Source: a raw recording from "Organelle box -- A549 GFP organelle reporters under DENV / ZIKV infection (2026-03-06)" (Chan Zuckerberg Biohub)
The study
Live A549 human lung adenocarcinoma cells, each well carrying one GFP-tagged organelle marker, were imaged in 3D every 6 h on a spinning-disk confocal, either uninfected (two wells) or infected with dengue or Zika virus.

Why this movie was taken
It is one of 16 uninfected control fields for this marker, from well A2, for comparison with nine dengue and nine Zika fields. It was not chosen for what it shows. Left: GFP-tagged TOMM70, a mitochondrial outer membrane marker, as a maximum projection that may not span the cells' whole depth. Right: label-free phase of the same field, one plane, reconstructed from brightfield. Scale 0.353 µm per pixel. Four frames, at 0, 6, 12 and 18 h after the first; filming began a few hours after virus was added to the infected wells. The frame listed as 3 had no cells in focus and is shown black, so it carries no information about the cells. Contrast is fixed, with gamma 0.7; the brightest parts can saturate. Bleaching, drift and focus are not corrected. Cells can move, divide or detach unseen between frames.

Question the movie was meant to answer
Without virus, do the mitochondrial network, cell shape and cell coverage change over the recording, and how?

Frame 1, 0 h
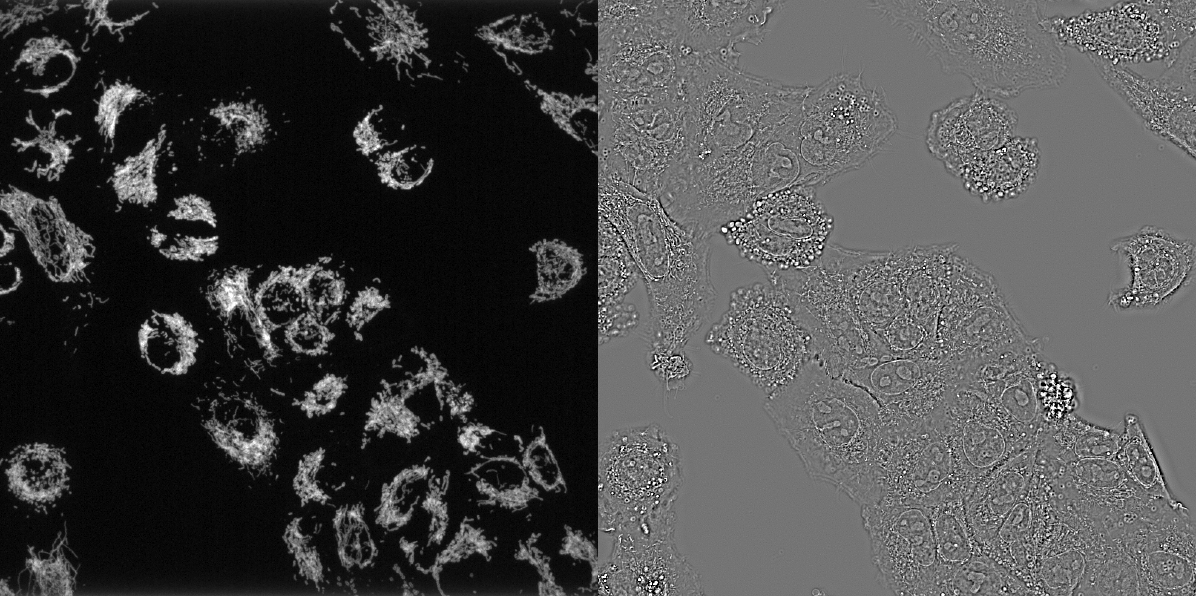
A549 cells are lung epithelial tumour cells that spread into flat, adherent islands. Their mitochondria make ATP, buffer calcium and carry MAVS, the platform for antiviral RNA sensing. GFP-TOMM70 marks the outer membrane, where TOMM70 helps receive chaperone-bound proteins for import. In mammalian cells generally, fusion and fission set mitochondrial length, while microtubule motors set their position. This uninfected field tests how far network, cell shape and coverage drift on their own, the baseline for judging any dengue or Zika effect.

At the start the culture is mostly attached and well spread but not confluent: cells cover about 70% of the field, as a continuous sheet with clear nuclei and nucleoli, beside open substrate and a few isolated cells. Most cells gather their mitochondria around the nucleus, as rings, crescents or one-sided caps, and send only scattered short rods into the thin periphery. Packed short tubules predominate, though a cell at the left edge holds longer, looser threads, so networks vary without virus. Several cells are compact and crowded with refractile granules, possibly lipid droplets or vacuoles. One small, very refractile body at the sheet's margin may be a rounded or dying cell, though TOMM70-positive mitochondria still lie within it. The granular outline with mitochondria in two banks holds a sharp oval nucleus between them and a fainter second nucleus beside it. With nuclei intact it is not in mid-division; it is either one binucleate cell or two cells pressed together. Three nuclei, each ringed by mitochondria, likewise crowd into one outline in the central cluster.

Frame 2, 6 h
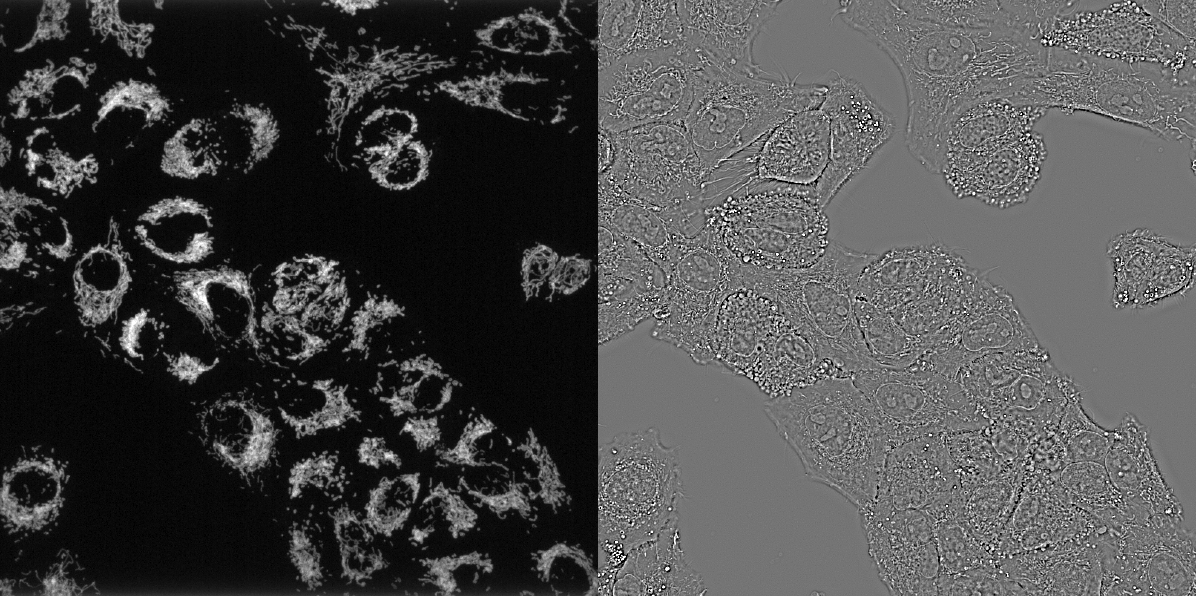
The uninfected cells keep spreading and migrating, joining neighbours while their mitochondria stay tubular and mostly perinuclear; coverage edges up from about 70% to 74% of the field. Cells at the left edge have closed the gap to the formerly separate granular cell. A spread cell at the upper right, which only touched the granular pair before, now wraps along its side, with long mitochondrial threads reaching into the new lamella.

In the upper left group a cell is probably in mitosis. It has drawn in to a compact, sharp-edged body, leaving fine retraction fibres on the substrate it covered, and its nuclear outline and nucleoli are gone. Rod-like bodies radiate from its centre, as condensed chromosomes do in prometaphase seen end-on, and most mitochondria lie to one side. In other cells, shrinking focal adhesions at mitotic entry let the margin retract and leave such fibres (PMC9106588). Without a DNA label this stays an inference.

The granular cell's single mitochondrial ring is replaced by two masses, each now beside its own nucleus where one was visible before, so division within the six hours is likely; a nucleus moving in from a neighbour is the alternative. The isolated cell at the right also now holds two masses, and division there is possible. The two-bank outline now holds its two nuclei side by side in one mitochondria-free space, so its banks reflect nuclear packing.

The neat rings of the central cluster have become a coarse tangle, probably as nuclei and mitochondria shift within their shared outline. No field-wide fragmentation or loss of TOMM70 signal appears. The refractile marginal body is gone from its place; a similar patch lies about 20 µm away inside the sheet, so it may have moved rather than detached.

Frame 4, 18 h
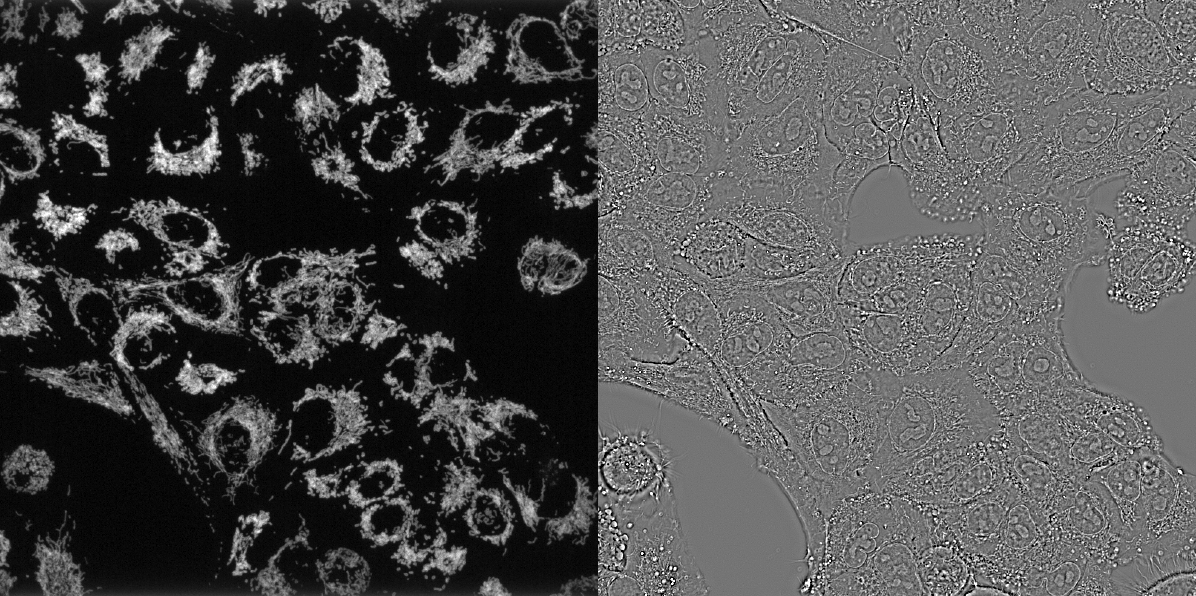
The uninfected cells have turned a patchy culture into a nearly continuous sheet covering about 90% of the field. The wide channel between the upper and central groups has shrunk to a small hole, the right-hand gap is smaller, and the once isolated right-hand cell now meets the sheet. Visible nuclei have risen from roughly 40 at the start to roughly 60, and several sit in close pairs with mitochondria on their outer sides, as sister cells would, so division probably contributed along with spreading and immigration. The blank 12 h frame hides the order and individual cell histories.

Mitochondria remain tubular and largely perinuclear, with no general fragmentation or loss of TOMM70 signal; the labelled area has grown with the cells while its mean brightness is unchanged. Along the lower-left gap, stretched cells carry long, parallel mitochondria, probably following microtubules aligned with the cell axis. That gap's smooth, concave margin suggests tension, perhaps from edge actin.

A cell inside the gap has rounded up, with fine fibres around it and its mitochondria drawn into a compact ball; mitosis or loosening adhesion could explain it. A round cell near the bottom edge is more probably mitotic, since it shows no nuclear outline and coarse clumps fill its largely mitochondria-free centre. A third rounded cell, cut off at the lower right, is ringed by retraction fibres. The central tangle now surrounds four nuclei within one granular outline. A multinucleate cell is possible, but a bright line running between two of the nuclei may be a cell border, which would favour tightly packed cells. The right-hand cell's bilobed mitochondrial mass encloses two nuclei, so it is binucleate or a pair of sisters.

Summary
A549 cells spread, crawl and divide until they nearly cover the substrate, while transport along the cytoskeleton and fusion and fission presumably keep remodelling their mitochondria. TOMM70 reports the outer membrane, so the movie shows network shape and position, not respiration or import.

At 0 h the cells formed a patchy sheet with isolated neighbours, and most held short, packed tubules around the nucleus. By 6 h cells had joined across the gap at the left and spread further at the upper right. One cell in the upper left group had drawn in, left retraction fibres and lost its nuclear outline, so it was probably in mitosis, and a granular cell with one nucleus had become two nuclei, each with its own mitochondria. By 18 h the sheet was nearly continuous, with roughly 60 visible nuclei against roughly 40 at the start. Growth, spreading and immigration probably all contributed. Cells stretched beside the lower-left gap held long, parallel mitochondria. A cell inside the gap had rounded up with its mitochondria in a compact ball, and two more rounded cells lay at the bottom edge, one of them probably mitotic. Most networks stayed tubular and perinuclear throughout.

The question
The movie answers this partly. Coverage clearly rises, from about 70% of the field at 0 h to 74% at 6 h and 91% at 18 h. Another field of this well and one from the second uninfected well rise similarly, to almost 90%. Cell shape changes locally, with spreading, probable mitotic rounding at 6 and 18 h, and stretching at a gap margin. Mitochondria rearrange within cells and run parallel in stretched ones, but I see no field-wide fragmentation, collapse or loss of TOMM70 signal: the labelled area grows with the cells and its mean brightness stays the same. Crowding, and compact mitochondria in rounded, possibly dividing cells, therefore occur without virus and should not alone be read as infection effects. The blank 12 h frame and six-hour intervals hide divisions, deaths and cell identities, and a projection that may miss part of the depth limits judgement of connectivity. Three fields from two wells still cannot represent all controls.

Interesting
1. A granular central outline encloses several nuclei in every usable frame, three at 0 h and four at 18 h, while the mitochondria around them pass from separate rings to a tangle. It could be a multinucleate cell, from failed cytokinesis or fusion, or tightly packed cells; a bright line between two nuclei at 18 h hints at a border. Confidence in several nuclei is high, in either cause low; membrane and DNA labels in 3D would decide.

2. The right-hand cell's mitochondria form one mass at 0 h, two at 6 h and one bilobed mass at 18 h, when two nuclei lie side by side inside it. Division, complete or without full separation, fits best; repositioning of an already binucleate cell, or replacement by another cell, remains possible. Confidence in the two nuclei is high, in the cause low to moderate. Imaging every few minutes with labelled DNA would test it.

3. Mitochondria run parallel to the stretched cells at the smooth lower-left margin at 18 h. Edge tension may align microtubules and, through them, mitochondria. Confidence in the alignment is high, in the mechanism low. Tubulin and actin labelling, laser cutting of the edge, and low-dose nocodazole could test it.

